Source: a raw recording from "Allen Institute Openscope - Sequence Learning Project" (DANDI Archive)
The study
Head-fixed mice on a running wheel passively watch three 2 s natural movie clips (A, B, C; greyscale close-ups of mice and their surroundings) while a multi-plane two-photon microscope images four visual cortical areas at two depths each. It asks whether cortical neurons come to predict a learned sequence, and whether this is common to several areas.

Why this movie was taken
It is one of many recordings made before, during and after training, not chosen for what it shows. This is a training session (one earlier on record), repeats 308-318 of 500 of fixed A-B-C, 31 min in. Awake male mouse 686381, 123 days old, Cux2-CreERT2;Camk2a-tTA;Ai93(TITL-GCaMP6f); lateromedial visual cortex (LM), 267 µm deep. GCaMP6f in upper-layer excitatory neurons brightens when a cell fires. Left: fluorescence, fixed contrast. Right: same field as dF/F against each pixel's median in this clip, 0% black to +31% white; flickering speckle is noise. 142 frames, about 0.42 s apart, 0-59.32 s; pixels 1.19 µm. Clips run back to back; A starts at -1.2, 4.8, 10.8 s and so on about every 6 s, with B and C 2 s and 4 s later. Running is near 0 cm/s, apart from slow running around 15-24 s (3 s means up to 4 cm/s) and about 1 cm/s at 51-54 s. Four raw frames are averaged per frame, motion-corrected, shrunk and smoothed, so fast transients are blurred; slow drift or bleaching is uncorrected.

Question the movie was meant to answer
Which cells in this LM field change in fluorescence during the repeated sequence, when, and is there any consistent relation to the clips or to running?

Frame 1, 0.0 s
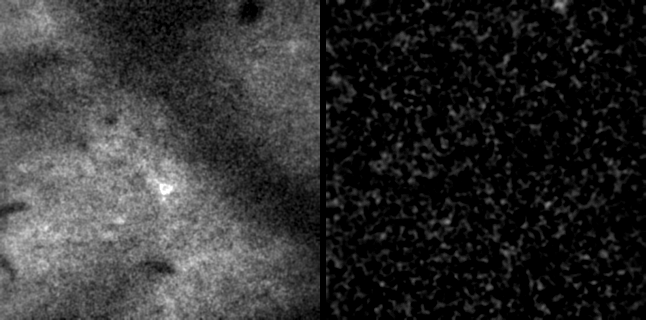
The excitatory neurons of upper-layer LM, a higher visual area driven largely by V1, carry GCaMP6f here, so spikes that let calcium into a soma should brighten it for a few hundred milliseconds or more. In other work on mouse visual cortex, layer 2/3 cells fire sparsely, and natural movies recruit small, selective subsets of them. After some 300 A-B-C repeats this session and an earlier training day, the test is whether particular cells fire at a fixed point in the sequence, perhaps in anticipation, or instead follow running and arousal.

The tissue is well perfused: short dark gaps are probably vessels crossing the plane, while the broad dim diagonal band is probably the shadow of a larger surface vessel absorbing light, so activity beneath it will be harder to detect. Most somata melt into diffuse neuropil glow. One cell beside the band stands out with a bright rim and darker centre, as expected when GCaMP stays out of the nucleus; its brightness could reflect high expression or resting calcium as much as firing.

Now, 1.2 s into clip A with the mouse almost still, the population looks quiet. The dF/F shows mostly noise, and that bright cell is not above its median; only a small patch at the far anterior-or-posterior edge (orientation unknown), above the vessel band, hints at activity.

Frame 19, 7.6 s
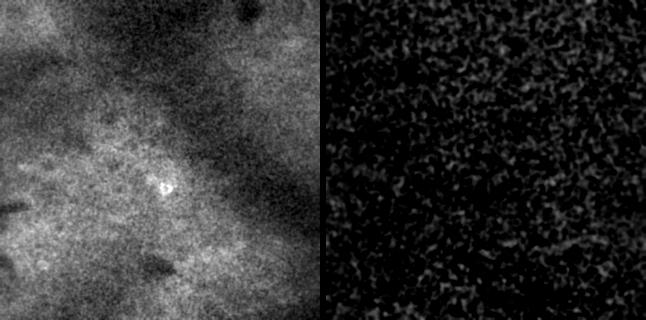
Small sets of LM neurons fired in turn through the first full cycle while most of the population stayed silent. Just as B began, at 0.8 s, two neighbouring spots lit up together (about 20% above their medians), and a different single spot at the field's edge followed 0.5 s into B. Late in C, at 4.6 s, an elongated patch on the bright-cell side rose weakly.

The strongest event came at 5.0 s, about 0.2 s into the next A: three compact, well-separated spots, probably somata, rose by about 20-30%, two on the bright-cell side of the vessel shadow and one across it. The brightest was already back at baseline 0.4 s later, while its two partners stayed up for that extra step, so it probably fired first, near the end of C, and they fired nearer A's first frames. All were gone by 5.9 s, as expected for GCaMP6f after a short burst of spikes.

The mouse was almost still, so running is an unlikely cause. Late-C content, A's onset, anticipation or coincidence all fit; the test is whether the same cells return near 10.8 s. The persistently bright cell showed at most a slight rise in mid-B, which favours high expression or resting calcium.

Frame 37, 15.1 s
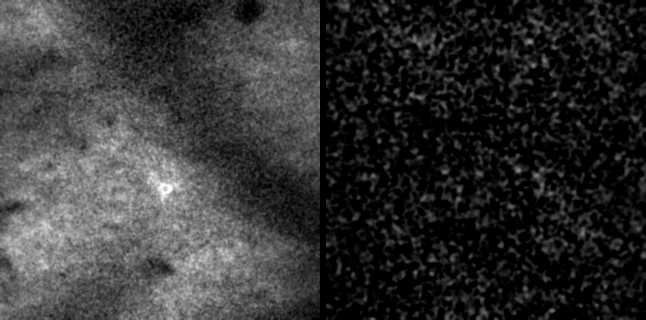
The first repeat already brings cells back at the same points in the sequence. In late B a spot at the field's edge and a patch beside the persistently bright cell, on the side away from the vessel shadow, rose at 8.4 s; in the next B the edge spot returned at 14.3 s and the patch at 14.7 s, now as a compact soma 26% above its median. The elongated late-C patch seen at 4.6 s also came back at 10.5 s, 1.7 s into C.

At 10.9 s, 0.1 s into A, the brightest cell of the earlier trio fired again, without clear signal from its two partners but with two other somata on the bright-cell side. All had faded by 0.6 s into A. This supports a link between that one cell and the C-to-A switch, while its companions look less dependable. Because GCaMP6f lags spikes, late-C content, anticipation or a very fast response to A remain open.

Field-wide fluorescence follows the clips too: in both cycles it is about 2% up in early A and in mid to late B, and about 2% down later in A. Neuropil driven by the visual input is a likely source. As slow running begins, 0.2 s into C, no broad rise sets it apart from earlier cycles.

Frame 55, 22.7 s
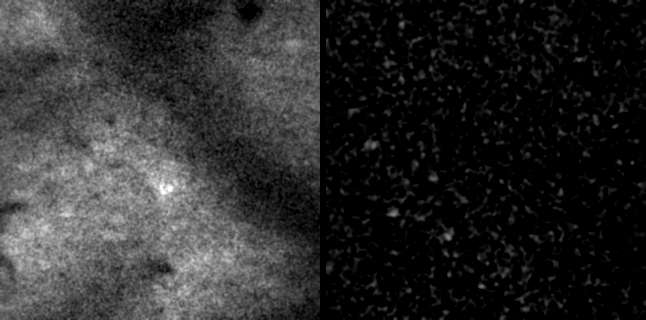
Sequence-linked cells kept firing on schedule through the start of slow running. The elongated late-C patch rose at 16.4 s and again at 22.3-22.7 s, 1.4-1.8 s into C, so it has now appeared in all four Cs seen to their end. The strong C-to-A cell followed at 16.8 s, just as A began, rose by about 33%, held for 0.4 s, and at 17.2 s was joined by its two earlier partners, one across the vessel shadow. The full trio of 5.0 s has therefore returned, with a fourth soma beside it. Now, 1.8 s into C, that main cell is faintly up again before A starts, so spikes late in C are the likelier drive.

The late-B sites also returned, the edge spot at 20.2 s and the soma beside the persistently bright cell at 20.6 s. Other firing was less regular: the fourth soma fired strongly again as B began, at 18.9 s, and a separate soma rose late in A, at 18.5 s.

Field-wide fluorescence rose at 21.5 s, 0.6 s into C, as in earlier Cs, and fell again while running continued. Running up to about 4 cm/s neither abolished nor clearly enlarged the sequence-linked responses.

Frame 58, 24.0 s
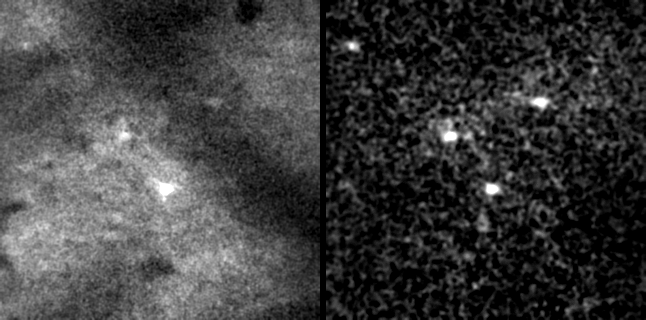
Two separate groups of LM neurons fired during this A, first a recurring one and then an unexpected one. At 0.2 s into A two compact somata brightened by about 26-30%. One is the cell that has now fired at all four C-to-A switches, already faintly up before A began, which points to spikes late in C; the other also fired beside it at the previous switch. The main cell's usual partners were only weakly up. Both somata had largely faded 0.4 s later, when one other spot rose briefly.

By 1.1 s into A, four different sites had risen abruptly: a close neighbour of the second early cell, a cell in the vessel shadow, a spot near the field's edge, and the persistently bright cell itself. Earlier I read that cell as merely high-expressing; it clearly can fire, though high expression may still contribute.

None of these four was similarly active at this point in the preceding As, so A's content alone is an unlikely cause. Slow running is ending, so arousal, an eye movement or chance could have recruited them. Diffuse fluorescence around the sites also rose, probably neuropil, but more than is usual for mid-A.

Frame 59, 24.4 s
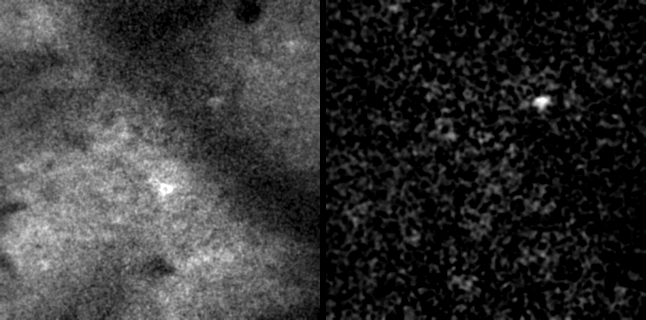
The four LM neurons that rose together in mid-A have already separated, so they shared a moment of firing but not its duration. By 1.5 s into A, the edge spot is back near its median, the persistently bright cell is only slightly above its own, and the third site keeps a faint trace. The cell in the vessel shadow has not declined at all: its signal held at about 30% above median across the two time points. A 0.4 s fall suits GCaMP6f after a brief burst of a few spikes, whereas a held signal means the remaining cell probably kept firing or fired again.

The bright cell again shows a bright rim around a darker centre, supporting high resting fluorescence with a short calcium transient on top. The diffuse glow around the sites has also faded, as expected if nearby neuropil was briefly co-active. A shared drive at about 1.1 s into A is possible, but this group was not active at this point in earlier As, and slow running is ending, so arousal or chance fits at least as well.

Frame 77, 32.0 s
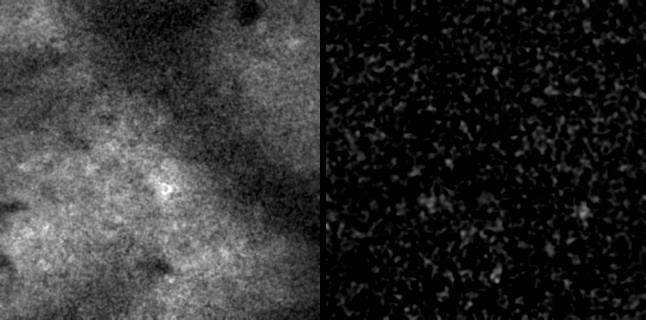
The regular sequence of LM responses resumed after the mid-A episode, which did not recur. The shadow cell cleared its calcium by mid-B, and in the next A it and its three companions stayed quiet, so fixed drive by A is unlikely.

The recurring cells returned in order. At 26.1-26.5 s, 1.2-1.6 s into B, the edge spot and the soma beside the persistently bright cell fired again. At 28.6 s, 1.7 s into C, the elongated late-C patch rose with another spot, having been silent earlier in that C, so its link to late C holds for a fifth time. At 29.0 s, 0.1 s into A, the C-to-A cell gave its strongest response so far, about 42% above its median, with weak signal from its usual partners.

A pair of spots well away from the shadow fired at the A-to-B switch, at 24.8 and 30.7 s, as it had at 0.8 s, so late A seems to have its own group. As B began, at 31.1 s, four more sites fired strongly, including the edge spot seen 0.5 s into the first B. One intense soma at 30.3 s, by contrast, had no precedent. Field-wide fluorescence rose about 3% in mid-B and fell again, as in earlier Bs, which favours clip-driven neuropil.

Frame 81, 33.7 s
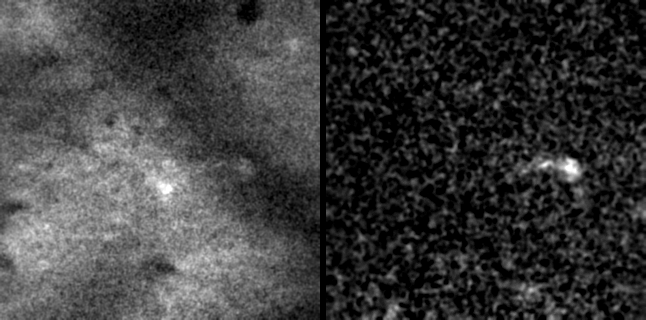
A neuron in the vessel shadow's flank became active late in B and built up to a strong peak in C. An elongated patch rose 1.5 s into B, stayed about 11-15% above its median across C's onset, and then doubled to about 27% at 33.7 s, 0.8 s into C. There a rounded, soma-like body with a thin process toward the bright cell shines, also in raw fluorescence, so it is probably a neuron with a dendrite. The elevation never fully lapsed, which suggests continued firing that intensified rather than two isolated bursts. It lies some 85 µm from the shadow cell of the mid-A event, so it is a different neuron.

This site was quiet through the earlier Bs and Cs, so neither clip drives it reliably; a state change, an eye movement or chance could have recruited it while the mouse was almost still. The tissue's fine structure stayed stable, which argues against a focus shift.

The usual late-B cells, the edge spot and the soma beside the bright cell, were barely up this time, so their recurrence is not perfect. A spot near the far edge peaked 0.3 s into C and is fading; it had been weakly active at about this point in earlier Cs.

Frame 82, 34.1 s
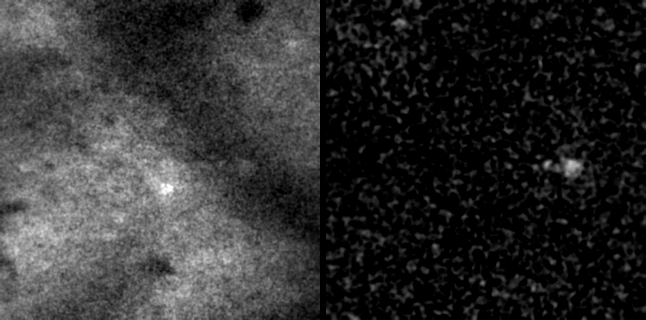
The neuron in the vessel shadow's flank is past its peak, though still well above its median. By 1.2 s into C its soma has dropped from about 27% to 19%, while the process toward the bright cell has almost gone, leaving one small spot. A partial fall over 0.4 s suits GCaMP6f after a burst, or weaker continued firing. The process may have faded first because thin dendrites, with more membrane per volume, usually clear calcium faster than somata, though its weaker signal would also sink into noise sooner.

Fluorescence across the field has dropped too, as it usually does after the first second of C, so less neuropil activity may exaggerate the fading. The soma stays elevated while its surroundings fall, and the tissue's fine structure is unchanged, so motion is an unlikely cause of its rise. The spot near the far edge has gone, and only a faint new patch appears across the field. This cell did not respond in the five earlier Cs, so C's content alone cannot explain its burst.

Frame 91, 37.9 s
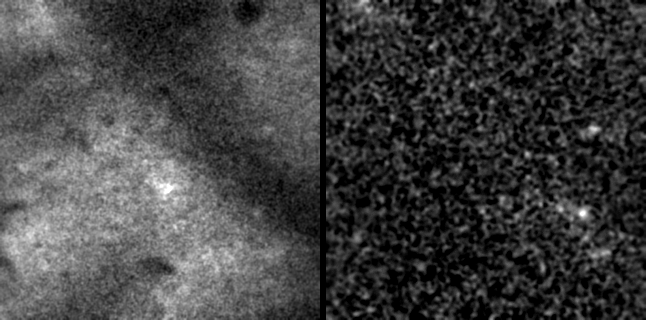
The flank neuron finished clearing its calcium as the regular C-to-A responses took over. It was still about 20% up late in C, at 34.5 s, fell to half that as A began, and was near baseline by 35.3 s, a decline that supports real firing behind its earlier rise.

Late in C, at 34.5 s, the elongated late-C patch appeared again with the spot that accompanied it last time. As A began, at 34.9 s, the C-to-A cell fired strongly, about 34% above its median, its sixth switch in a row. By 0.4 s into A it had halved, and its partner across the vessel shadow was up; the third member of the trio was not. All had faded by 36.2 s. The partners thus lag the main cell and join only on some repeats.

The population then stayed quiet through late A, with no return of the mid-A group. Now, 1.0 s into B, a compact spot on the bright-cell side of the shadow shines where one rose 1.2 s into an earlier B, with a second on the shadow's far flank. The field-wide rise of about 4% matches those in earlier Bs and is probably driven neuropil. The mouse is nearly still, so running is an unlikely cause.

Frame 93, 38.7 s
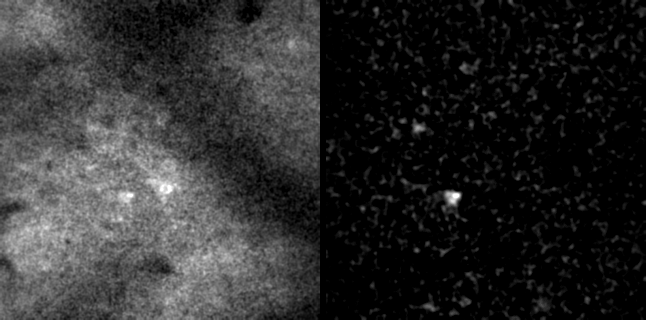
LM's late-B cells fired in their usual order and more strongly than before. The two sites active 1.0 s into B were down to background at 1.4 s, when two compact spots at the field's edge had replaced them, one reaching about 35% above its median; both have risen at this point in most earlier Bs. They too had almost gone 0.4 s later. Such brief rises suit a few spikes each.

Now, 1.8 s into B, a two-lobed patch shines beside the persistently bright cell, on the side away from the vessel shadow, about 27% up and also clear in raw fluorescence. It is probably a soma with an adjoining dendrite or neighbour. It is the site that fired 1.6-1.8 s into four of the five preceding Bs, skipping only the last, so its link to late B is fairly strong though not perfect.

The edge spots lead and this soma follows by about 0.4 s, as at 14.3-14.7 s and 20.2-20.6 s. Different cells may therefore answer successive moments of B. With C not yet on, late-B content or anticipation of C could drive the last of them; running cannot, as the mouse is almost still.

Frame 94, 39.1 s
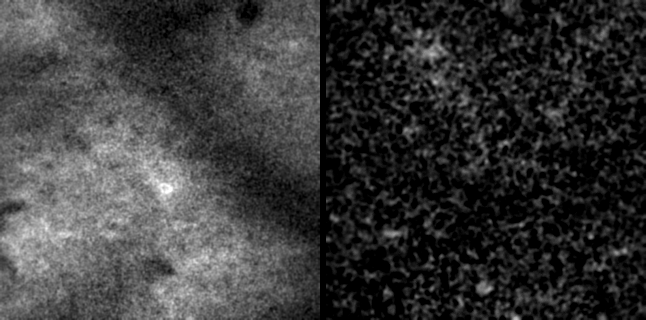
The late-B neuron or small group beside the persistently bright cell has stopped signalling 0.2 s into C, so its burst did not visibly continue into the new clip. Its patch went from about 27% above its median to background in a single 0.4 s step, in raw fluorescence too. It dropped just as fast after several earlier late-B responses, which favours a short burst of a few spikes with quick calcium clearance; the tissue's fine structure shows no focus shift.

Field-wide fluorescence rose slightly, as it tends to in early C, and most visibly in a patchy zone along the vessel shadow's flank, far from the bright cell, with no clear soma shape. Neuropil driven by C's first frames is the likely source, though arousal could add to it. A compact spot near the field's edge may be one active soma.

The flank neuron that burst in the previous C is not clearly elevated, but it peaked later, near 0.8 s, so the test is still ahead.

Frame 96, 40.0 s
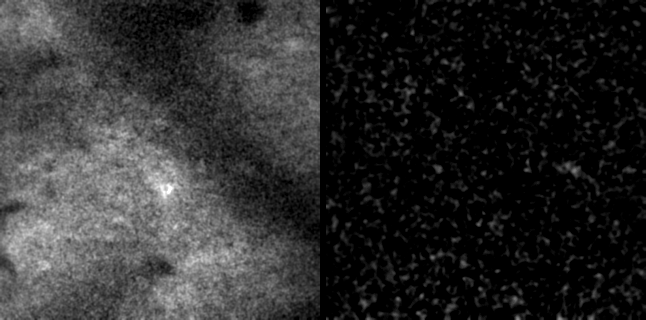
The neuron in the vessel shadow's flank has come back weakly, while an edge neuron fired briefly and fell silent. At 1.1 s into C a small irregular patch, about 12% above its median, lies where the flank neuron reached 27% in the previous C. It is probably the same cell, firing less, since it had stayed near baseline since its earlier burst cleared. Two consecutive Cs now show it active, but the five before did not, so C's content is not enough on its own; its responsiveness may have risen for a while.

The spot near the field's edge, already faint 0.2 s into C, nearly doubled to about 19% at 0.6 s, with a second small spot lighting up near the same border. Both were at background by 1.1 s, consistent with brief bursts of a few spikes.

The diffuse rise had mostly gone by 0.6 s and the field dimmed further, as in earlier Cs, which fits driven neuropil quieting again.

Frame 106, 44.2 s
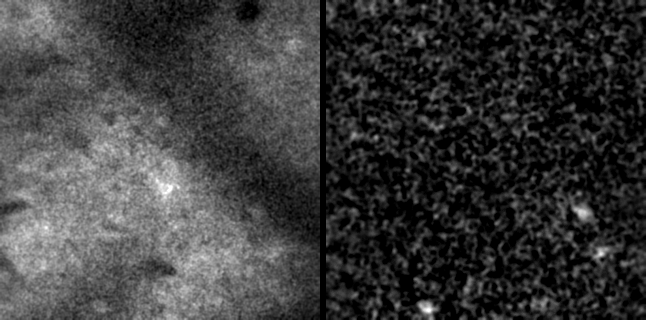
The late-C and C-to-A cells fired again on schedule, and the persistently bright cell gave its second burst. At 40.8 s, as C ended, three compact spots were up on the bright-cell side: the late-C patch, the cell that has now fired at all seven C-to-A switches, and a third beside the bright cell with no clear precedent. The C-to-A cell was already about 22% up around A's onset and lasted another 0.4 s, so late-C spikes are the likelier cause.

At 1.2 s into A the bright cell itself rose strongly, its dark centre filled and a faint streak, perhaps a dendrite, led away. The field was dim then, favouring real firing. It had fallen by B's onset, as after a short burst. Its previous burst came at nearly the same point in A, at 24.0 s, but it was silent there in the other As seen, so any drive by A is unreliable. The flank neuron's weak signal lasted to 40.4 s.

Now, 1.3 s into B, three spots shine: the recurrent edge spot, about 21% up, a spot in the shadow's flank that has fired at this point in several Bs, and its neighbour, seen before in B and also faintly active during A. Mid-B thus again has its own set of cells.

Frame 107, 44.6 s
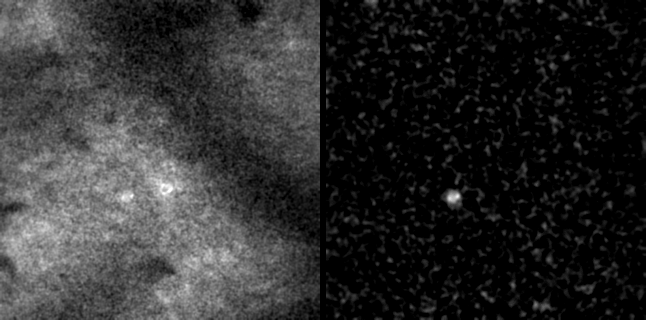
The late-B neuron beside the persistently bright cell fired again 1.7 s into B, just as the three mid-B cells active 0.4 s earlier fell to near baseline. Its compact, soma-sized signal, about 23% above its median, is also clear in raw fluorescence. The rise in one step, while the field dimmed, favours a burst of spikes, and the tissue's fine structure shows no sign of a focus shift.

The position matches the patch seen late in earlier Bs, although the signal is rounder now. This cell has fired 1.6-1.8 s into six of the eight Bs so far, missing only the first and, nearly, the fifth after it that preceded the flank neuron's burst. Its order is steady too: edge spot first, this soma about 0.4 s later. Late-B content is the simplest drive; anticipation of C also fits, because C always follows here and has not yet begun. Running is an unlikely cause, as the mouse is almost still.

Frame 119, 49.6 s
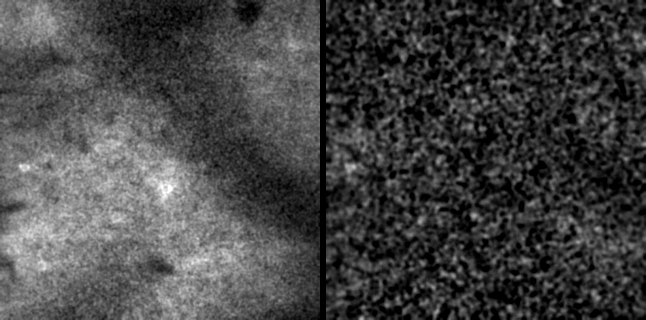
The early-A trio has come back as the same three LM cells. The late-B cell was at background by 0.5 s into C, and the late-C patch rose again at 46.3-46.7 s. Then, 0.2 s into A, the recurring C-to-A cell reached about 39% above its median, with its two partners at the positions they held at 5.0 s, one of them across the vessel shadow. The main cell had begun to rise at 46.7 s, just before A; the partners had not. This order suggests late-C drive for the first and A's first frames for the others. All were gone 0.9 s later, as GCaMP6f allows after a short burst. The persistently bright cell is not elevated 1.1 s into A, weakening its mid-A link.

One of the late-A pair fired weakly at 48.8 s, and at 49.2 s, 0.3 s into B, the edge spot seen in early B at 1.3, 19.4 and 31.1 s reached about 38%. It skips more Bs than it answers, yet keeps its timing.

Now, 0.7 s into B, the field has brightened by about 5%, the largest of the rises that come in every mid-B. Driven neuropil is likely, with arousal before the running around 51 s perhaps adding to it.

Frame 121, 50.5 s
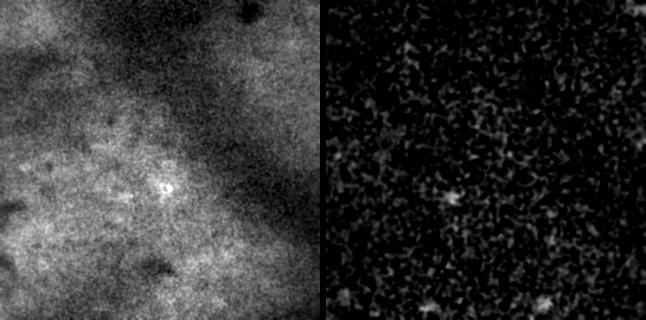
B's familiar cells fired in their usual order. At 1.2 s into B, the compact soma in the vessel shadow's flank rose sharply, by about 27%, its strongest response yet, with a weaker neighbour that has accompanied it in several Bs; both were at background 0.4 s later, as after a few spikes.

Now, 1.6 s into B, the late-B soma shines beside the persistently bright cell, on the side away from the shadow, at about 15%, with the two recurrent edge spots up at the same time. This soma has now fired in seven of nine Bs, usually at 1.6-1.8 s. With C not yet on, late-B content or anticipation of C could drive it. The field has dimmed since mid-B, as it did in most earlier Bs, while the tissue's fine structure is unchanged, so a focus shift is an unlikely explanation for these rises. Response size varies from repeat to repeat much more than timing does.

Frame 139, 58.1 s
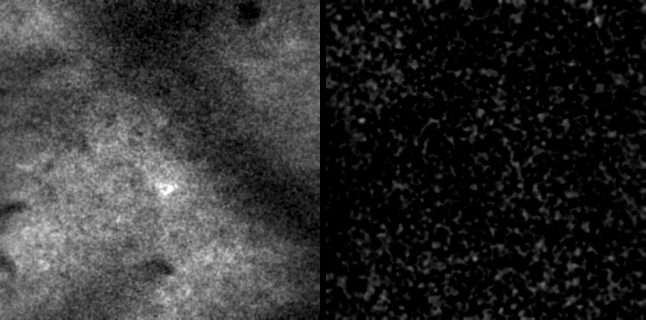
The sequence-linked cells kept their schedule through a second bout of slow running, while one edge neuron fired unusually long. That neuron, at the field's border, rose as C began at 50.9 s, peaked near 32% at 51.3 s and stayed up for about 2 s, to 53.0 s. It was at most about 10% up in other Cs, so running, arousal or chance is likelier than C's content.

The late-C patch gave its strongest response at 52.6 s, about 23%, and at 53.0 s, 0.1 s into A, the C-to-A cell reached about 44%, its largest so far and its ninth switch in a row. One of the late-A pair followed at 54.7 s, the mid-B flank cells at 56.0 s, the edge spots at 56.4 s and the late-B soma at 56.8 s, about 20% up, its eighth of ten Bs. It was quiet 0.6 s into B and is again now, 1.2 s into C. The persistently bright cell stayed quiet.

Running around 51-54 s brought no sustained population rise. Instead the field fell about 6% below its median at 53.4-54.3 s, deeper than the usual late-A dip, then recovered. Less neuropil activity or tissue movement could explain it: the fine structure was least stable around 52.6-53.0 s.

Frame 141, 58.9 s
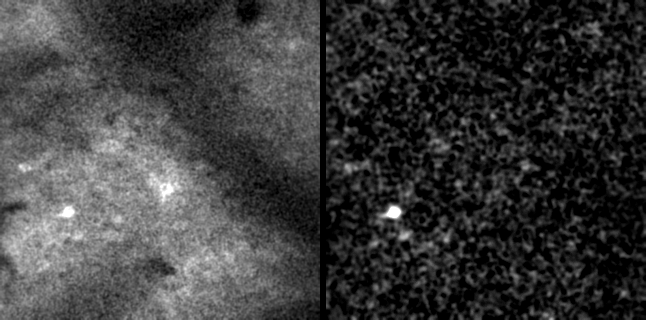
The recurring LM neuron fired its burst at the C-to-A switch for the tenth time in ten. It was at background 1.6 s into C, then rose about 35% as A began and became one of the brightest objects in raw fluorescence. A short tapered process, probably a proximal dendrite, leaves the soma. Several spikes are likely, and so large and local a rise is hard to explain by the slight field-wide brightening that usually opens A.

The soma lies at the same position at every switch, so it is very probably one cell. Because it is already strong when A has only just begun, and was sometimes rising slightly before, late-C content or anticipation fits better than a response to A's own frames. Its firing here has never been seen without A following, so this movie alone cannot tell those apart.

The elongated late-C patch rose at 58.5 s, also for the tenth C in ten, and faded as this burst came. Only faint spots accompany it, so firing remains sparse. The mouse is almost still, and the cell fired the same way during earlier running, so running is not the cause.

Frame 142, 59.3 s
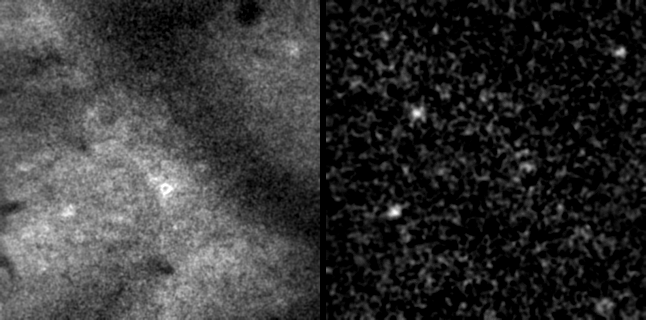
The C-to-A neuron is already clearing its calcium as its two usual partners rise 0.4 s into A. Its soma fell from about 35% to 21% above its median in 0.4 s and its process vanished, so strong firing probably did not continue. The partners, one on the same side of the vessel shadow and one across it, are now up by about 17-19%, both also visible in raw fluorescence.

These are the same three positions as at 5.0, 17.2 and 47.1 s, so the trio is a real recurring group. The main cell appears at every switch, its partners clearly in only about half and often later. That order fits spikes late in C for the main cell and a response to A's first frames for the partners, with transmission less certain from repeat to repeat. The tissue's fine structure shows no clear focus shift. Activity remains sparse, but its timing is tied to the clips, and no cell follows running consistently.

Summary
GCaMP6f reported sparse, brief firing that followed the A-B-C sequence. Most upper-layer LM excitatory neurons stayed near baseline, but small sets fired at fixed points and usually cleared calcium within a second. One soma fired at all ten C-to-A switches seen (about 20-45% above its median), and an elongated patch fired late in all ten Cs (about 11-23%). A soma beside the persistently bright cell fired late in eight of ten Bs, usually just after a spot at the field's edge. Two partners of the C-to-A cell joined in early A on about half the repeats. Other sites recurred in mid-B, early C and at the A-to-B switch. Field-wide fluorescence also followed the clips, up about 2% in early A, mid-B and early C, probably driven neuropil. Irregular events stood apart: a mid-A group at 24.0 s, a flank cell around 33.7 s, and an edge cell active for about 2 s from 50.9 s.

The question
Yes, in part. Many active cells have a consistent relation to the clips: for about a dozen recurring sites, phase in the 6 s cycle was far tighter than after shuffling cycle timing. None follows running consistently; sequence-linked responses continued during slow running, and the 6% field-wide dip at 53.4-54.3 s did not occur in the stronger bout. Fixed order alone cannot separate clip content from anticipation. A recording of the same field before training, with clips shuffled, helps: at the matched position the late-C site fired late in all five Cs whatever came before or after, the edge site fired only in B, and one early-A partner fired after A's onset even when C had not preceded it. Content is therefore enough for these three. The C-to-A cell fired at the end of three of five Cs there, before B or C, but also on grey, so it is less certain; the late-B soma responded clearly in only two of twelve Bs. Matching is by position only.

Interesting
1. The C-to-A cell often starts before A and looks anticipatory, yet in the shuffled recording it could fire after C without A. Late-C content is the likelier drive. Omitting A after training, or swapping it for B, would test for any added prediction.

2. Timing is steadier than size. An edge spot answered B in only four of ten repeats, always 0.2-0.5 s after onset, and strongly when it did. In V1, movie responses are likewise precise in time but unstable in gain across weeks (PMC8397750). Some apparent failures may be one or two spikes, which population GCaMP6f imaging often misses (PMC8060029). Track gain against pupil size and eye position over all 500 repeats.

3. The mid-A group and flank cell fired strongly without a fixed place in the sequence. At 24.4 s one of four co-active sites held at about 30% while the others fell, so it probably kept firing; the cause is a guess. Fine tissue structure stayed stable in both episodes, which argues against a large focus shift. Eye tracking and the other imaged areas would show whether such events are local.

